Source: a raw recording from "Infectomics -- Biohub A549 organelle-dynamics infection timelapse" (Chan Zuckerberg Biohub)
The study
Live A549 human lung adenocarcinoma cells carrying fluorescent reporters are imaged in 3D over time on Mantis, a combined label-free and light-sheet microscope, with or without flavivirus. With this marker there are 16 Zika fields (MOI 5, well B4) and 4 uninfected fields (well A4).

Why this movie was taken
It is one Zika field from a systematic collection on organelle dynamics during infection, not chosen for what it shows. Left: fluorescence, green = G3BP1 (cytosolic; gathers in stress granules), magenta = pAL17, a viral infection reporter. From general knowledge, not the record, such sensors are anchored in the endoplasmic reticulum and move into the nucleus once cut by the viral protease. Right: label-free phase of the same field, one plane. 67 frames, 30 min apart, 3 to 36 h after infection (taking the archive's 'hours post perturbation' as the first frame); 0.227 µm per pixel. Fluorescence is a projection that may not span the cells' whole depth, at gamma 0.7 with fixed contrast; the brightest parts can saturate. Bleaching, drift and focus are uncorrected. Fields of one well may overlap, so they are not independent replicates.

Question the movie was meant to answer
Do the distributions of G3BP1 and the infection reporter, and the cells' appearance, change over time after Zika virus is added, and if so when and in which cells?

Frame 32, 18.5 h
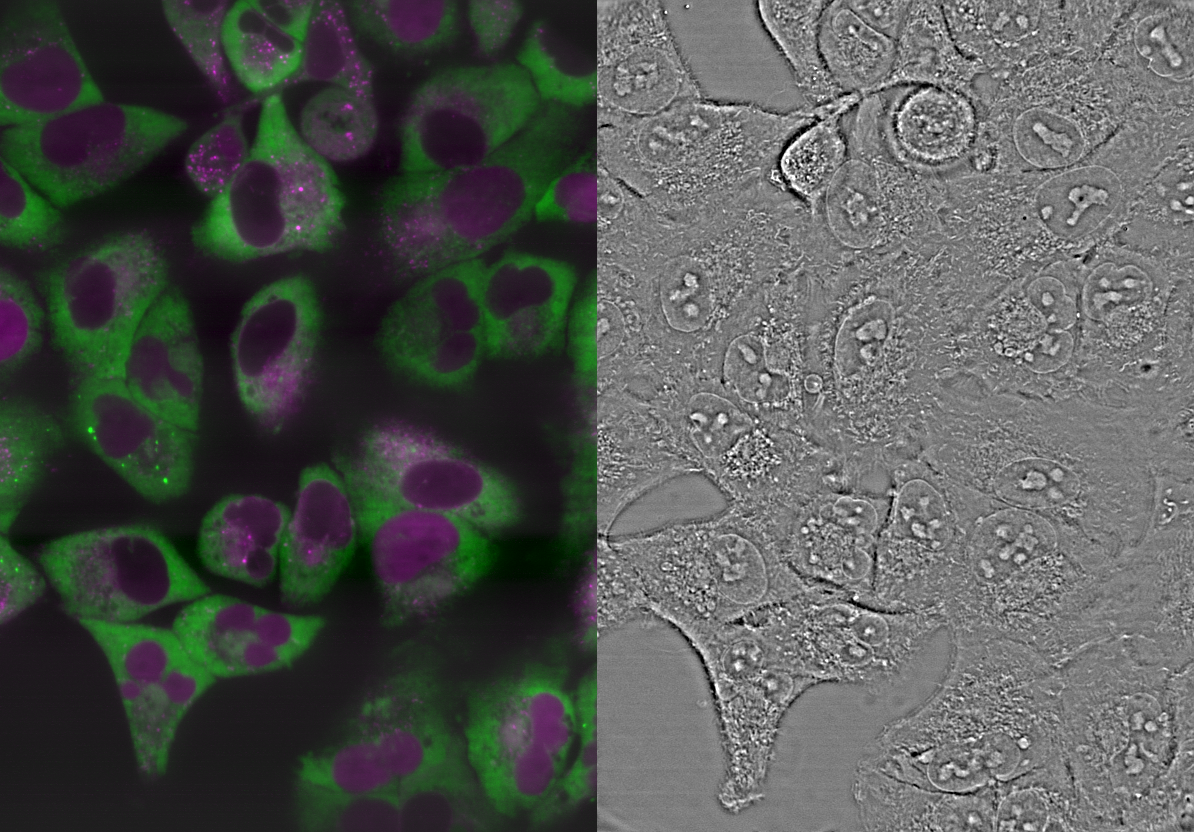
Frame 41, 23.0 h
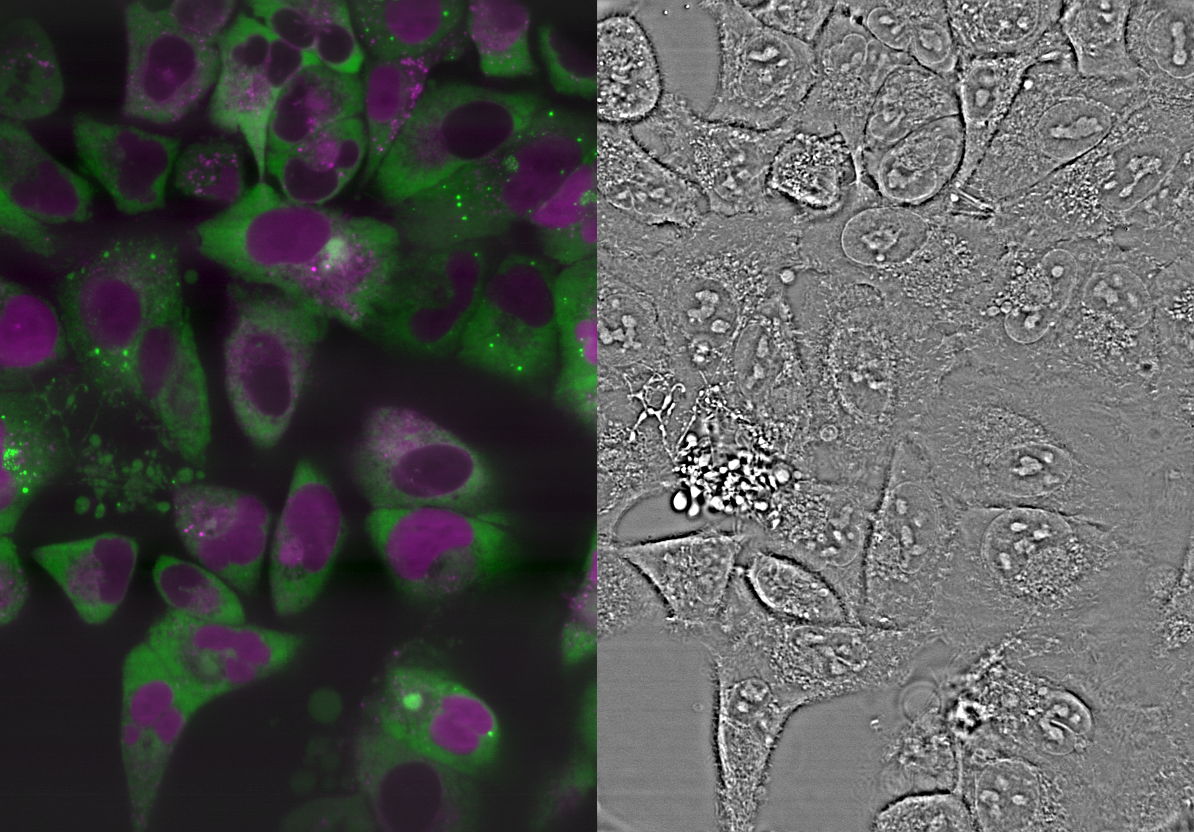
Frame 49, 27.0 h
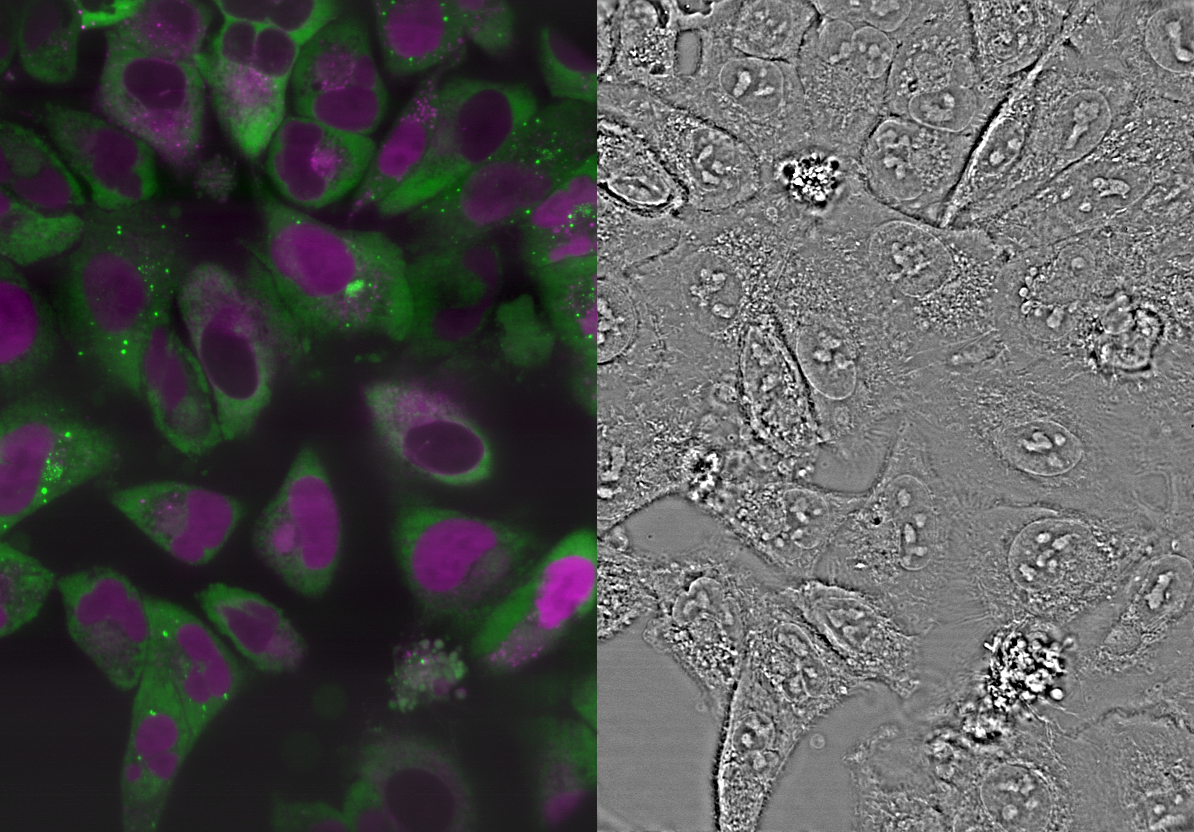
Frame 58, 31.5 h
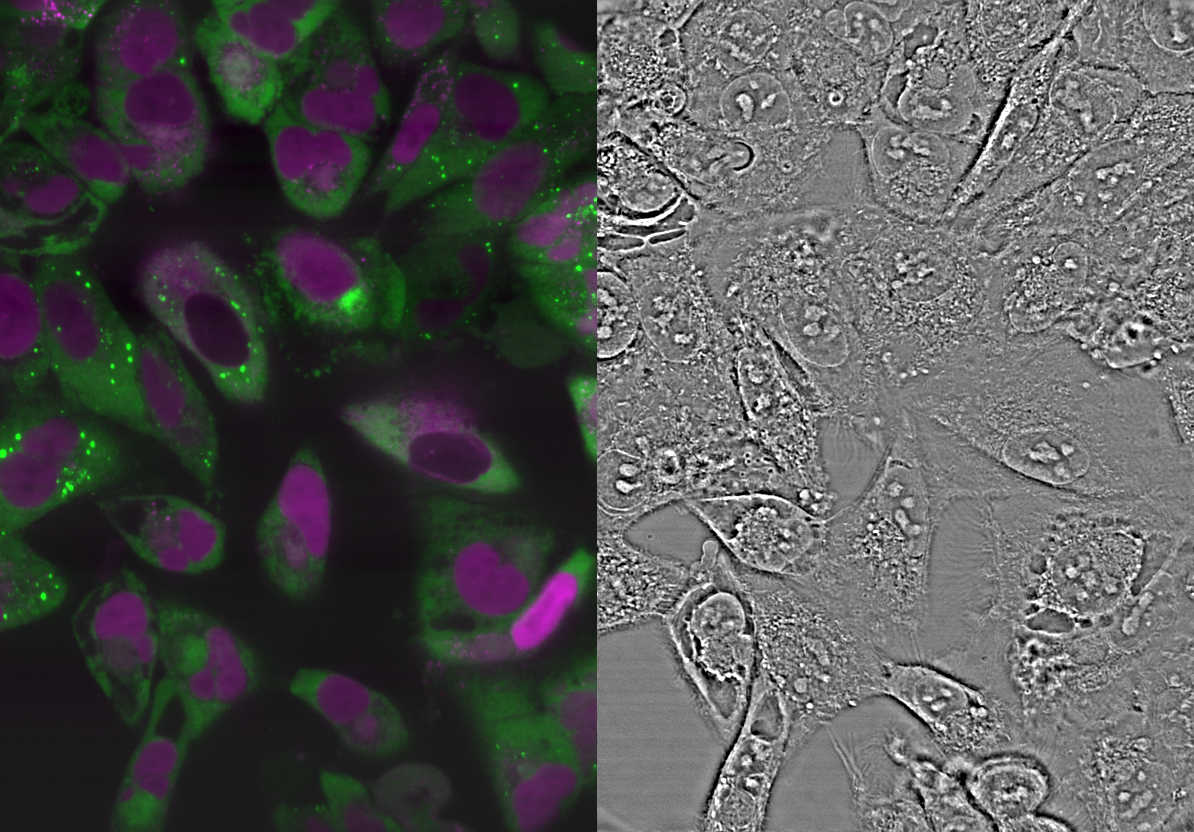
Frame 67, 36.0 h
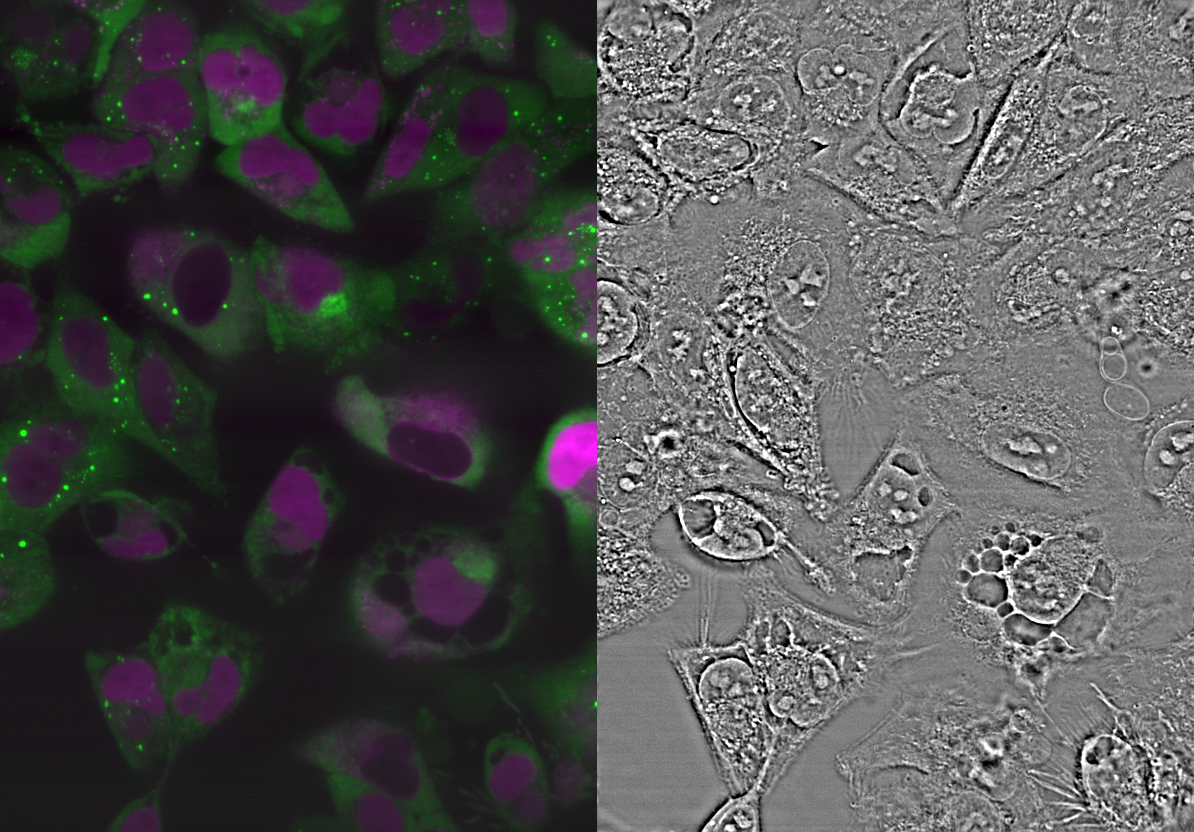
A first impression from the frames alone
Long-lived juxtanuclear G3BP1 body that starts diffuse, condenses, then loosens. A hazy G3BP1 patch appears among pAL17 signal at about 21.5 h, as nuclear pAL17 is rising. It becomes compact and irregular by 25.5 to 27 h, brightest around 29 to 31 h, and looser by 33 to 36 h. It stays single, at one site beside the nucleus, for more than 14 h, while small foci come and go elsewhere. That differs from ordinary scattered stress granules. It could be G3BP1 recruited to a viral ER zone, an aggresome at the centrosome, or granules that aged into an aggregate. Published work disagrees on whether G3BP1 gathers at Zika replication sites, so live timing relative to the reporter is useful.

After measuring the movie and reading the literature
Stress-granule protein gathers beside nucleus during Zika infection
In one Zika-infected lung cell the stress-granule protein G3BP1 formed a hazy patch beside the nucleus that shrank, regrew and lasted about 15 hours; three other infected cells showed similar bodies for only a few hours, and none was seen by eye in two uninfected fields.

What made this body, and whether its site is viral, could not be tested: no viral RNA, viral protein or aggresome marker was imaged, and automatic detectors did not separate infected from uninfected fields. What follows is a description plus inference.

G3BP1 is spread through the cytosol of resting cells and gathers in scattered granules under stress. In this Zika-infected A549 cell a haze of G3BP1 appears beside the nucleus at about 20.5 to 21 h, inside pAL17-rich cytoplasm. It covers about 35 to 43 µm2, shrinks to 6 to 13 µm2 by 25 to 27 h, then regrows to 41 to 57 µm2 from 29 h and remains to 36 h. The regrowth, missed by the first reader, coincides with the cell thinning at its edge. The reported loosening is weak.

Bleed-through does not explain it, since magenta puncta and nuclei are dark in green, and a fold does not explain the late body, which is 3 to 4 times cytosol while pAL17 is low. The early haze could partly reflect thickness in the projection.

Across four infected fields I followed four compact bodies, in three of the fields. A haze clearly came first in three of four. Only this one lasted beyond 14 h; the others dispersed within roughly 3 to 6 h, one just before its cell lysed. The fourth field shows granule rings and clusters around juxtanuclear zones. Many reporter-positive cells had no body, and I have no denominator. None was seen in two uninfected fields, by eye only; all fields share one well per condition.

The leading reading, at about 40%, is that G3BP1 enters a virus-remodelled ER zone and condenses there. Against it, one body arose in a cell with dim nuclear reporter, granules in another field surround the zone rather than fill it, and published A549 work found no G3BP1 in Zika replication organelles. Merged stress granules, or an aggresome-like deposit in a failing cell, remain serious rivals, the latter particularly for the long late phase.

No paper comes with the data. The nearest paper I opened places G3BP1 at Zika replication complexes in fixed Huh7 cells; perinuclear Zika ER compartments have been filmed. What is left as new is the live sequence in a few cells: haze, compaction, then dispersal or, once, regrowth. I did not find that in print, but the search was limited. It needs the 3D stacks, a viral marker and a blinded count.

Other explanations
1. Ordinary stress granules merging or clustering at the cell centre (about 25%). For: small foci in the same cells at similar times; re-clustering beside the nucleus in 001001 and 001003; dots within the forming 001001 body at frame 32. Against: 3 of 4 bodies begin as haze, although 30 min steps could hide fusion. Needs: TIA1/PABP stain, cycloheximide.
2. Aggresome-like deposit of tagged G3BP1 in a stressed cell (about 22%). For: one juxtanuclear site, long life, irregular shape, regrowth as the cell retracts. Against: the other 3 bodies disperse in hours; none seen in uninfected cells. May explain the late phase of the main cell alone. Needs: p62, gamma-tubulin, FRAP.
3. RNase L-dependent or other RNA condensate (about 9%). For: wild-type A549 make RNase L bodies after dsRNA. Against: those are expected to be small and scattered (established knowledge).
4. Fold, projection, focus or bleed-through (about 4%). Rejected for the late phase. The early haze, where pAL17 is also raised 1.45-fold, could partly be thickness seen in projection.

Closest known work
NEAREST: PMC6613768 (Bonenfant 2019; opened, passages). Fixed Huh7 cells, Zika MOI 5, one day; G3BP1 localises with dsRNA/NS5, colocalises with E and co-sediments with replication complexes. Same: G3BP1 at Zika sites. Left as new: a live time course in A549 with haze, compaction and dispersal or regrowth; the viral identity of the site is not shown here.
PMC10830107 (Burke 2024; opened, passages): A549 lacking RNase L, Zika MOI 10, 24 h; 10% of infected cells had stress granules, and G3BP1 did not enrich in replication organelles; G3BP1 and viral RNA condense when eIF4A is inhibited. Same: A549, Zika. Differs: RNase L knockout, fixed, result against the viral-zone reading.
PMC10754076 (opened, passages): live Zika ER clusters converge on a perinuclear main compartment. No G3BP1 in the passages returned, which were cut short.
PMC11962251 (review; opened, passages): says flaviviruses recruit G3BP1 to replication sites; no live time course in passages read.
PMC9640912 (abstract only): live protease-cleaved ER reporter for dengue.
PMC12282152 (abstract only): an arterivirus recruits G3BP1 to replication sites without stress granules.
PMC5533921 (Hou 2017) and PMC4054376 (TIA-1 at perinuclear tick-borne encephalitis sites): not opened; known only from citations in checks.

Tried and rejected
AGAINST THE READING: three automatic body detectors did not separate infected from uninfected fields; thick cytoplasm, rounded cells and edges gave many hits in both. In a check control fields gave 60 and 71 long tracks against 71, 114, 94 and 86 in infected fields, and tracks of similar contrast occur in both. In a check the main body was the longest main-movie track (32 detections, median ratio 2.59), and tracks printed for control A_4_001001 had median ratios 1.6 to 1.85, but output for the other control was cut off. Absence in controls is therefore visual, unblinded and from sampled frames.
NOT RUN: a check (nuclear pAL17 timing, quantification of the second cell, better detector) returned no output; no such numbers exist and the call budget was then spent. A check failed on a missing module. Two uninfected fields and one listed infected field were not opened.
PROJECTION: the data are a projection that may not span the cell. It cannot show whether G3BP1 lies within, above or around the pAL17 zone, and may inflate the early haze. It would not by itself create a body 3 to 4 times cytosol in all of 19 frames (49 to 67) while pAL17 is low. Movies are whole, not excerpted or averaged over time.
REJECTED: simple condense-then-loosen; the body regrows to its largest after 27 h.

